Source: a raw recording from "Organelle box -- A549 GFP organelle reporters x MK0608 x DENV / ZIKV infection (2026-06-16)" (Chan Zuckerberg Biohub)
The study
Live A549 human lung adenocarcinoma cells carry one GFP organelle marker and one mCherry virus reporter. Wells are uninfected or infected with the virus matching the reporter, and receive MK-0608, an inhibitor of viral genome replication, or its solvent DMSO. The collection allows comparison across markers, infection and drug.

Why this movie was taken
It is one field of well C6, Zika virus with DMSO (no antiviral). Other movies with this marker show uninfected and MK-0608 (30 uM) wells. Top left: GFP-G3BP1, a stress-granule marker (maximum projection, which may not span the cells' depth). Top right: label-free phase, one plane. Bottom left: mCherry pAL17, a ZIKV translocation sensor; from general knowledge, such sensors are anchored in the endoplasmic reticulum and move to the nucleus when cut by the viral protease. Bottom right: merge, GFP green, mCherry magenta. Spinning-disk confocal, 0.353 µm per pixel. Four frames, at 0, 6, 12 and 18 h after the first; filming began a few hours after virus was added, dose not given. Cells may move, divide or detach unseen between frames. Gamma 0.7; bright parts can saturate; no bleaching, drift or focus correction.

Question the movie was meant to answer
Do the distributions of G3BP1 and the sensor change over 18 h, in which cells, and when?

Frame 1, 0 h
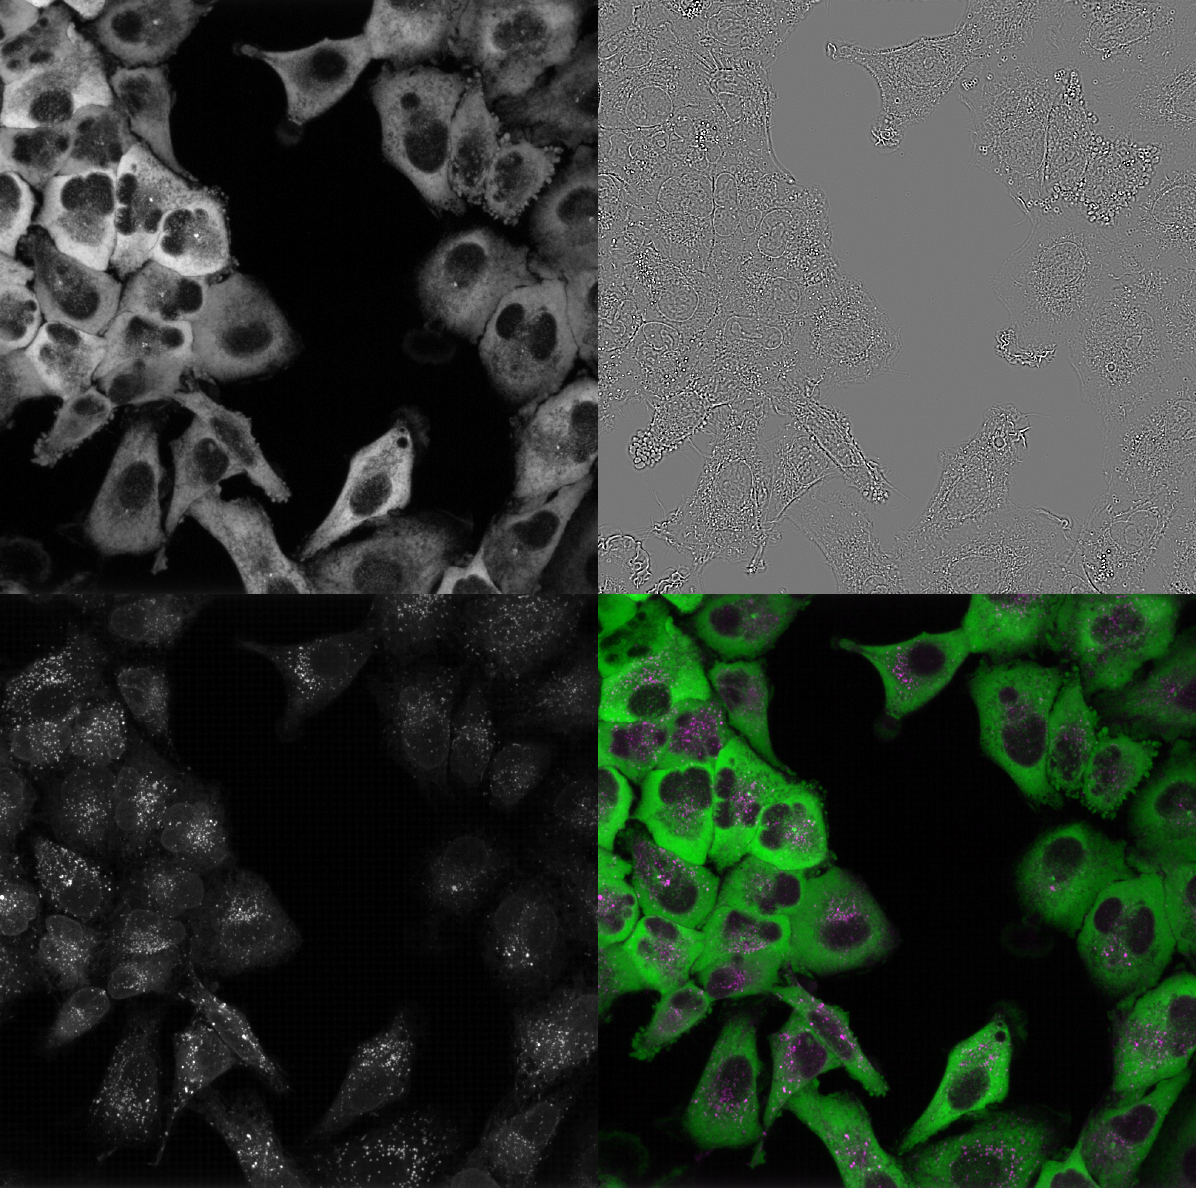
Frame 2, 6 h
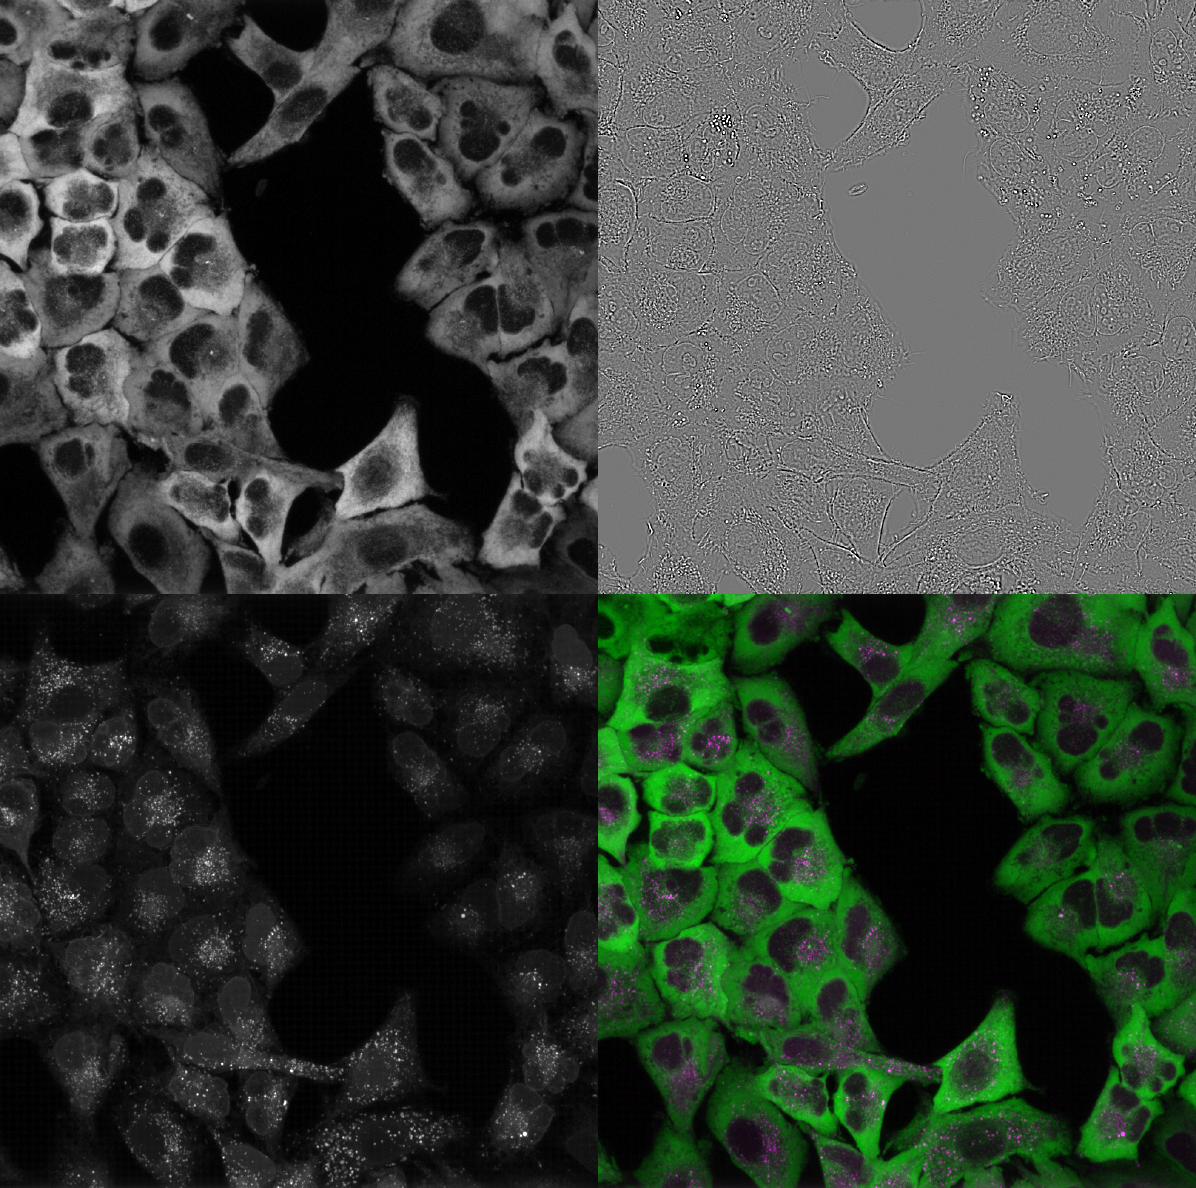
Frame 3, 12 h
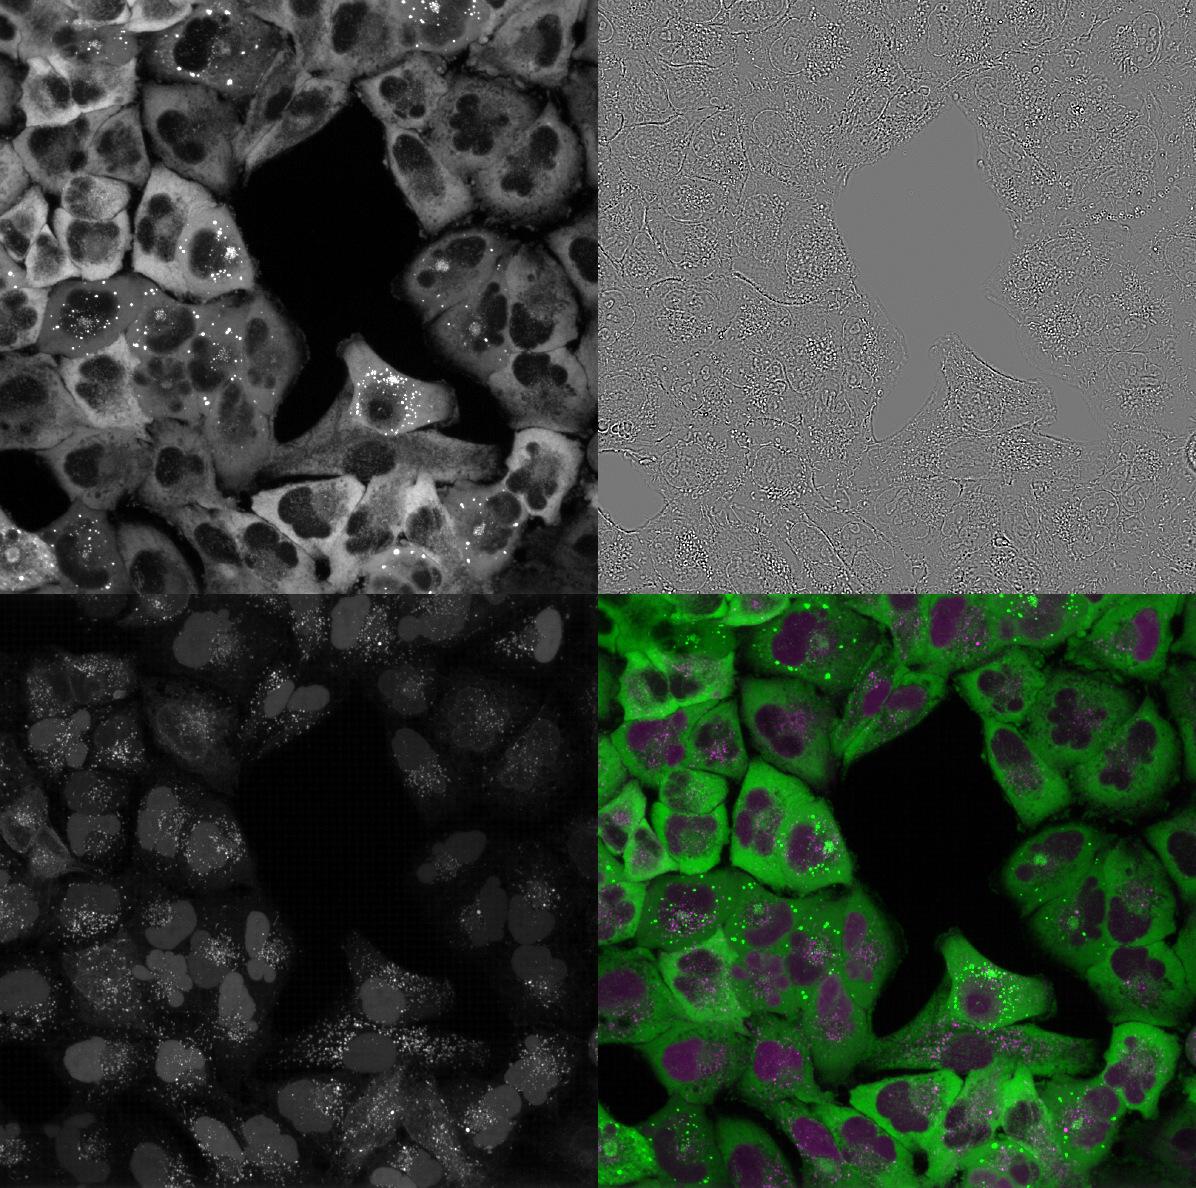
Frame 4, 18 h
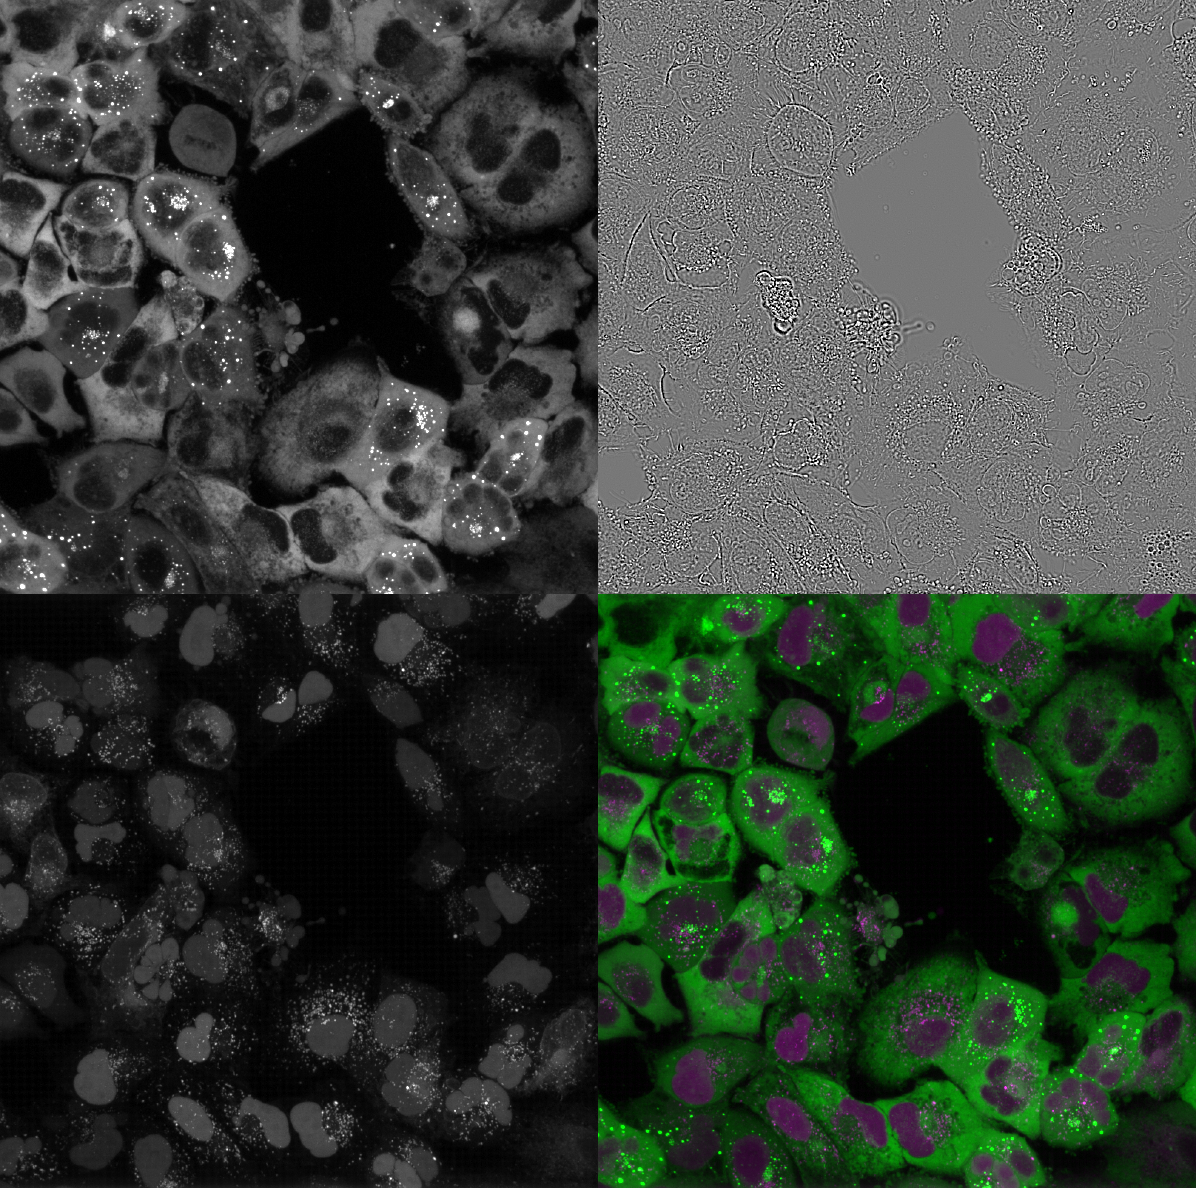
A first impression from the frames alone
One cell can hold two G3BP1 populations: scattered round foci and a tight cluster of foci beside the nucleus. Frames: several multifocal cells carry discrete round foci spread out to the periphery, plus a dense patch of foci in the zone cupped by the nucleus. At 18 h the gap-side pair, the elongated cell opposite and the dim cell in the sheet all show both. Knowledge: PKR-driven stress granules and RNase L-dependent bodies are both possible in A549 cells, and flavivirus replication membranes lie beside the nucleus. Inference: the two populations may differ in composition, for example peripheral RNase L bodies and a virus- or centrosome-associated cluster. One population being gathered inward along microtubules would look the same. G3BP1 alone cannot separate these.

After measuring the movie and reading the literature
Stress-protein dots gather beside nuclei in Zika-infected cells
In many, not all, of the Zika-infected lung cells that form bright dots of the stress protein G3BP1, some dots are packed beside the nucleus while others are scattered, but nothing in the images shows that these are two kinds of dot.

What would decide the claim could not be run: staining for dsRNA, NS3, TIA1 or gamma-tubulin, RNase L or PKR knockouts, nocodazole, and z-stacks. So whether packed and scattered foci differ in kind is untested.

What is seen is an arrangement. At 12 and 18 h many multifocal cells have round foci in the cytoplasm and a compact patch beside the nucleus. Such arrays are absent at 0 and 6 h. In 34 of 46 selected infected DMSO cell-frames, from three fields of one well, the densest 4-µm-radius disc held more foci than random placement gives. With nuclei excluded this fell to 23 of 46. Four of the five cells the first reader named pass without that exclusion; the spindle-shaped cell does not.

The arrangement is visible in three of three other fields of the well and not in the one uninfected field. In the one MK-0608 infected field, six multifocal cells mostly look patch-free, but three of six pass the basic test and one of six passes with nuclei excluded. The drug difference is p=0.04, then 0.09 matched for focus number, 0.13 with nuclei excluded and 0.26 with both. It hints at dependence on viral replication and does not establish it.

The maximum projection could have produced part of the effect, by stacking foci in the thick perinuclear region, and I cannot exclude that it produced all of it. Diffuse GFP in the patch was not raised in C6_3 (0.73, 0.92) but was slightly raised in C6_0 (1.10), and it is a poor measure of thickness. The roughly fivefold density is inflated by choosing the densest disc.

Brightness gives conflicting signs: patch foci are dimmer in 6 of 12 cells at 12 h, brighter in 19 of 28 at 18 h. Crowding and saturation could explain both; width is unresolved. Sensor puncta are denser at the patch, which shows a shared juxtanuclear position, not a replication site.

The nearest paper opened, PMC10830107, reports G3BP1 granules in ZIKV-infected RNase L-knockout A549 and no G3BP1 enrichment in replication organelles. PMC6613768 reports G3BP1 with replication complexes in Huh7, and PMC13288479 clustering of vesicles at the MTOC in A549. What is left as new is the live-cell count by position.

I favour one granule response crowded beside the nucleus (about 50%), over two condensates (28%), projection and nuclear exclusion alone (19%) and artefact (3%).

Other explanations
1) Two different condensates, scattered RLBs/SGs plus a patch tied to viral membranes or the MTOC: about 28%. For: position; finer, dimmer patch foci in some 12 h cells; few patches by eye under MK-0608. Against: no property separates the two consistently; the drug contrast is weak (observed/expected 1.67 versus 1.31, p=0.04; focus-number-matched p=0.09; nuclei excluded p=0.13; matched and nuclei excluded p=0.26; six drug cells, several edge-cut); 3/6 drug cells still pass. G3BP1 was not enriched in ZIKV replication organelles in RNase L-knockout A549 (PMC10830107). Untestable here: dsRNA/NS3/TIA1/PABP staining, knockouts, nocodazole.
2) Projection of ordinary foci through the thick perinuclear part plus exclusion from the nucleus: about 19% as the whole cause. For: masking nuclei cuts 34/46 to 23/46; median diffuse GFP in the patch was slightly raised in C6_0 (1.10) and up to 1.57 in single C6_3 cells; maximum projection collects foci from all depths. Against: half still pass; the patch is compact and off-centre; diffuse GFP was not raised in C6_3 (medians 0.73, 0.92), though this is a poor thickness measure. No z-stack, so not excluded.
3) Autofluorescence, bleed-through or display: about 3%. Foci appear between 6 and 12 h and are not seen as arrays in the uninfected field; zooms show green foci mostly distinct from mCherry puncta. Saturation alters brightness, not position.

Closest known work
Nearest: PMC10830107 (opened, passages read). ZIKV in RNase L-knockout A549 gives G3BP1 stress granules in 10% of infected cells at 24 h; viral RNA is depleted from them and G3BP1 is not enriched in replication organelles; RLBs and SGs are generally mutually exclusive in A549. Same virus, cell type and marker; differs in knockout line, fixed cells and no scoring by position. Its Fig. 6A-B captions suggest images that could show granule position; not viewable.
PMC6613768 (opened, passages): in ZIKV-infected Huh7, G3BP1 localises with dsRNA/NS5 sites and is isolated with replication complexes; other cell type, no patch plus scattered foci in the passages.
PMC13288479 (opened, passages): WNV and ZIKV vesicles cluster at the MTOC in A549, needing microtubules and HDAC6; G3BP1 granules in about 30% of WNV-infected cells. Fig. 2J caption (G3BP1/dsRNA/NS3, WNV) could show the relation; no text on it found.
PMC7008361 (opened, passages): RLBs differ from SGs in composition; no perinuclear cluster found.
PMC13336449 (opened, passages): flavivirus sfRNA with G3BP1; juxtanuclear sfRNA masked out, cytoplasmic puncta scored.
PMC11234502 (opened, passages): review; RLBs in flavivirus infections. PMC8177694 (opened, passages): nothing on position.
PMC12282152 (not opened, abstract): arterivirus proteins recruit G3BP1 to replication sites.
Left as new: live-cell counts of G3BP1 foci by position in ZIKV-infected A549. Granule formation, and juxtanuclear clustering of viral vesicles, are both known.

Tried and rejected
Whole-field neighbour counts also picked up edge texture and cytoplasmic grain in uninfected cells; not used. A bright-area patch detector gave similar counts in infected, uninfected and 0 h frames: it failed as a detector, so absence in A6_0 rests on viewing, not on a validated count. Width by scale-space sat at its lower limit. Fold-density is inflated because the densest disc was chosen. Brightness is limited by saturation. Order of appearance cannot be resolved at 6 h spacing. Ellipses were hand-drawn, unblinded, on selected cells; p-values are uncorrected. No remaining tool calls allowed a random-point control for the sensor rings or a per-cell test of C6_5.

